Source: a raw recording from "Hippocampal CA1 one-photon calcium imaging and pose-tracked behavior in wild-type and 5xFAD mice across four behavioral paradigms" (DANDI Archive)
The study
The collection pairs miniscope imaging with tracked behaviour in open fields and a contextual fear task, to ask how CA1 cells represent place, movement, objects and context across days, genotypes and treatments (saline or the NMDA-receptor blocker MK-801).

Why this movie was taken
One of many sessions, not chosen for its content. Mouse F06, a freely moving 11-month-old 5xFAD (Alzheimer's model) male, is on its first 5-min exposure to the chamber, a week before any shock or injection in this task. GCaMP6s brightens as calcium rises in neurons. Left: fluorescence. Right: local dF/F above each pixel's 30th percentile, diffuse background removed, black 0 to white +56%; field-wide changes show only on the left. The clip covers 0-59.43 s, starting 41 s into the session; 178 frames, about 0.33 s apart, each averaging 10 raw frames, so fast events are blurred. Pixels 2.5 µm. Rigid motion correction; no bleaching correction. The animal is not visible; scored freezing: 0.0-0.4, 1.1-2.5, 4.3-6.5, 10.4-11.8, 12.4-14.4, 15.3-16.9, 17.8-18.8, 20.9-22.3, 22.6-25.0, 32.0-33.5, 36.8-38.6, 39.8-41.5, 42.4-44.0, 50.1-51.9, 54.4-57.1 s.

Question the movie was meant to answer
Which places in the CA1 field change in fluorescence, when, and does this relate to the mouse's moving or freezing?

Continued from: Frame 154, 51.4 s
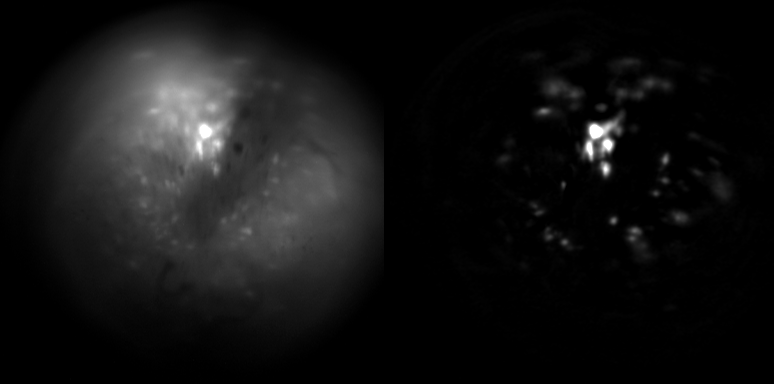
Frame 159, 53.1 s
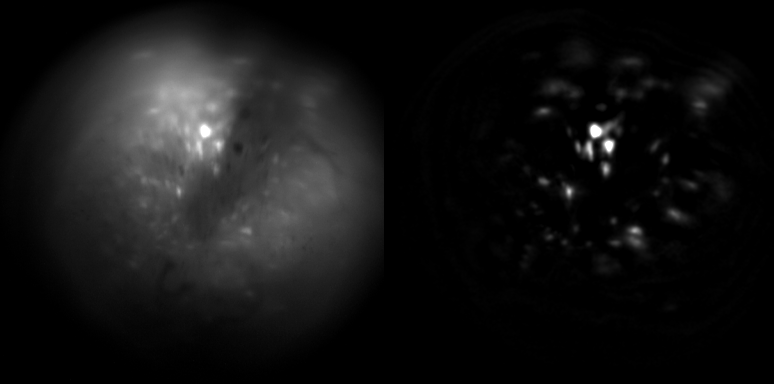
CA1 activity switches from clearance back to recruitment around the end of the freeze at 51.9 s, and new cells keep joining as the mouse moves. The upper of the two recently bursting somata rebrightens by 52.0 s while the one below it keeps fading, so it has probably burst again on its own input. By 52.4 s a far-side source low in the sheet strengthens. So does the side limb of the elongated source, while the main segment does not; this independence favours an overlapping cell over the branched process considered earlier.

On the near side of the vessel, a diffuse signal at 52.7 s sharpens by 53.1 s into a bright compact source, also in raw fluorescence. This is the repeating cell again, in its ninth burst, about 8 s after the last, and a neighbour joins it. Four of its nine bursts began in scored freezes and five in movement, so its firing follows neither state; recurring input or a rhythm of its own are both possible. Diffuse signals higher beyond the vessel also appear, but faint ripples there suggest motion may contribute. Renewed movement or new place input could drive these staggered onsets; recruitment near 26 and 44 s also followed movement, and the sheet stayed mostly quiet after 33.5 s, so the link remains loose.

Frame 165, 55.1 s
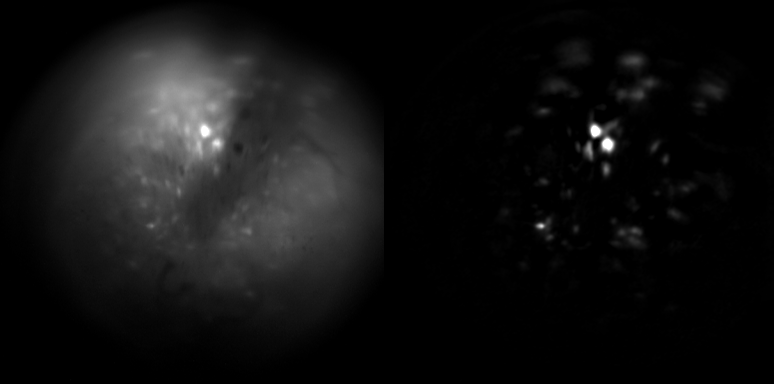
CA1 activity narrows onto a few strongly firing cells while most others clear their calcium, and this starts before the mouse pauses at 54.4 s. The upper of the two neighbouring somata, rebrightened by 52.0 s, rises again to about 90% above baseline at 53.7 s, then eases to about 75% by 55.1 s in raw fluorescence. Its saturated look into the freeze therefore probably reflects clearance from a high peak, not steady firing. The soma below it fades. The repeating cell's rise near the vessel dims steadily from 53.1 s and is almost gone by 55.1 s, the same brief course as its earlier bursts.

Low in the sheet, a two-part source emerges by 53.7 s during movement; its main part lies where the low cell's neighbour burst near 29 and 35 s. It brightens through the freeze onset, so pausing did not recruit it. A short process above the round soma and thin branches below the elongated source show faintly from about 53.4-53.7 s, then weaken, perhaps dendrites carrying brief calcium.

Diffuse sources toward the top persist as the ripples subside, making real activity likelier than motion alone.

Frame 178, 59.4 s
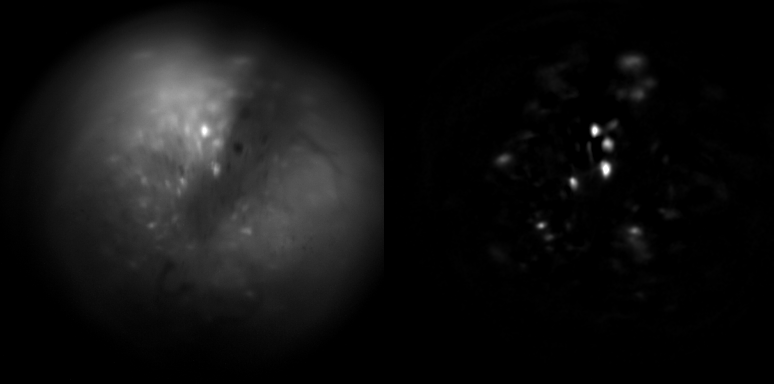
CA1 activity runs down through most of the freeze and then restarts in a few cells, one during the pause and others once the mouse moves. Until about 56.5 s most sources dim together, and the field-wide signal falls by about 8%, as expected when bursts stop and calcium is cleared. The low cell's neighbour, however, steps up from about 60% to 80% above baseline at 56.4 s, within the freeze, so it bursts while the mouse is still. A diffuse far-side source also rises before the freeze ends, by 56.8-57.1 s, and a compact one near it follows by 58.1 s, after it.

The lower soma of the bright group, fading since about 49 s, climbs by 58.1 s and is intense by 58.8 s, so it has burst anew. A cell lower along the vessel and one toward the outer sheet join between 58.1 and 58.8 s, then start to dim. The faint strand between the first two is probably a dendrite; it does not show that they are connected.

The elongated source thins to a fine line, so a process did contribute, contrary to my later preference for overlapping cells alone. Across the clip, the diffuse field-wide signal falls in every scored freeze of a second or more, whereas in single cells movement often accompanies recruitment but neither guarantees it nor is required for it; place tuning remains untested.

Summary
CA1 pyramidal cells convert excitatory input into bursts, which load them with calcium; inhibition probably keeps most of the sheet quiet. Here, small groups took turns being active. Early activity was sparse (0-15 s), and stronger single-cell rises followed from about 18 s. From 26 s, during movement, the outer and low cells burst strongly, peaking near 28 s; cells on both sides of the vessel joined around 30 s, and about a dozen more places began to rise at 31.6-31.9 s, just before the freeze at 32.0 s.

A second expansion began between 44.3 and 45.0 s. A V-shaped source resolved into a strongly active round soma, and activity spread to its neighbours and across the vessel by 49.0 s. Decay began before the freeze at 50.1 s, as expected when bursts end and calcium is cleared over seconds. A few cells were recruited again around 52-54 s and 56-59 s. By 59.4 s the round soma and a few neighbours remained bright.

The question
Rises occurred on both sides of the vessel, strongest in the near-side sheet: the outer and low cells near 28 s, the cluster at the vessel edge at 49.0 s, and a few of its cells at 59.4 s.

The clearest link to behaviour is in the diffuse fluorescence of the whole field. It fell in all 14 scored freezes of a second or more and rose again with movement, lying about 3-5% lower around freezes. The same direction appeared in other mice, including a wild-type male, so it is not specific to 5xFAD. Neuropil and out-of-focus cells falling quieter is the likely reading, but blood flow and focus are not excluded.

Single cells follow behaviour loosely. Calcium rises began at about 4.2 per second across the field in movement and 2.5 in freezing, but this gap came almost entirely from the two large expansions (25.5-32 and 44-50 s); outside them the rates were 2.6 and 2.4. Some cells burst within freezes (14.1, 18.5, 56.4 s), movement after 33.5 s recruited only a few, and the decline near 50 s began before the pause. In other work, place coding continues in immobility (PMC13400744). Freezing therefore neither silenced CA1 nor reliably triggered its changes. One minute, slow GCaMP6s and unknown position prevent a test of tuning.

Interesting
1. One cell on the near side of the vessel burst nine times, 4-8 s apart, four times starting in freezes and five in movement. The repetition is certain, its cause is not: recurring input and intrinsic rhythm both fit. Wild-type mice also have sources that rise repeatedly, so amyloid need not be involved. Tracked position and unaveraged frames would test it.

2. Adjacent cells near the round soma became active in succession from 45 to 49 s. They may share inputs or weak local inhibition; slow calcium waves caused by viral GCaMP expression move at 5-25 µm/s in CA1 (PMC11265795), close to the pace here, though no clean front was seen. Scattered light and overlap leave confidence low to moderate. Onsets were more clustered over 2 s than shuffled times at 30-32 and 44-49 s, but within two frames only at 31.6-31.9 s, so shared drive is likelier than one brief volley. Two-photon imaging, source separation and lower expression would help.

3. The round soma stayed bright from about 45 to 59.4 s, at the display ceiling until about 55 s, then fell slowly. Prolonged firing, amyloid-related hyperactivity or slow clearance are possible, but one wild-type mouse showed sources lasting 20-30 s, so long events alone do not mark 5xFAD. Matched event durations, plaque labelling and paired electrical recording with imaging would separate them.

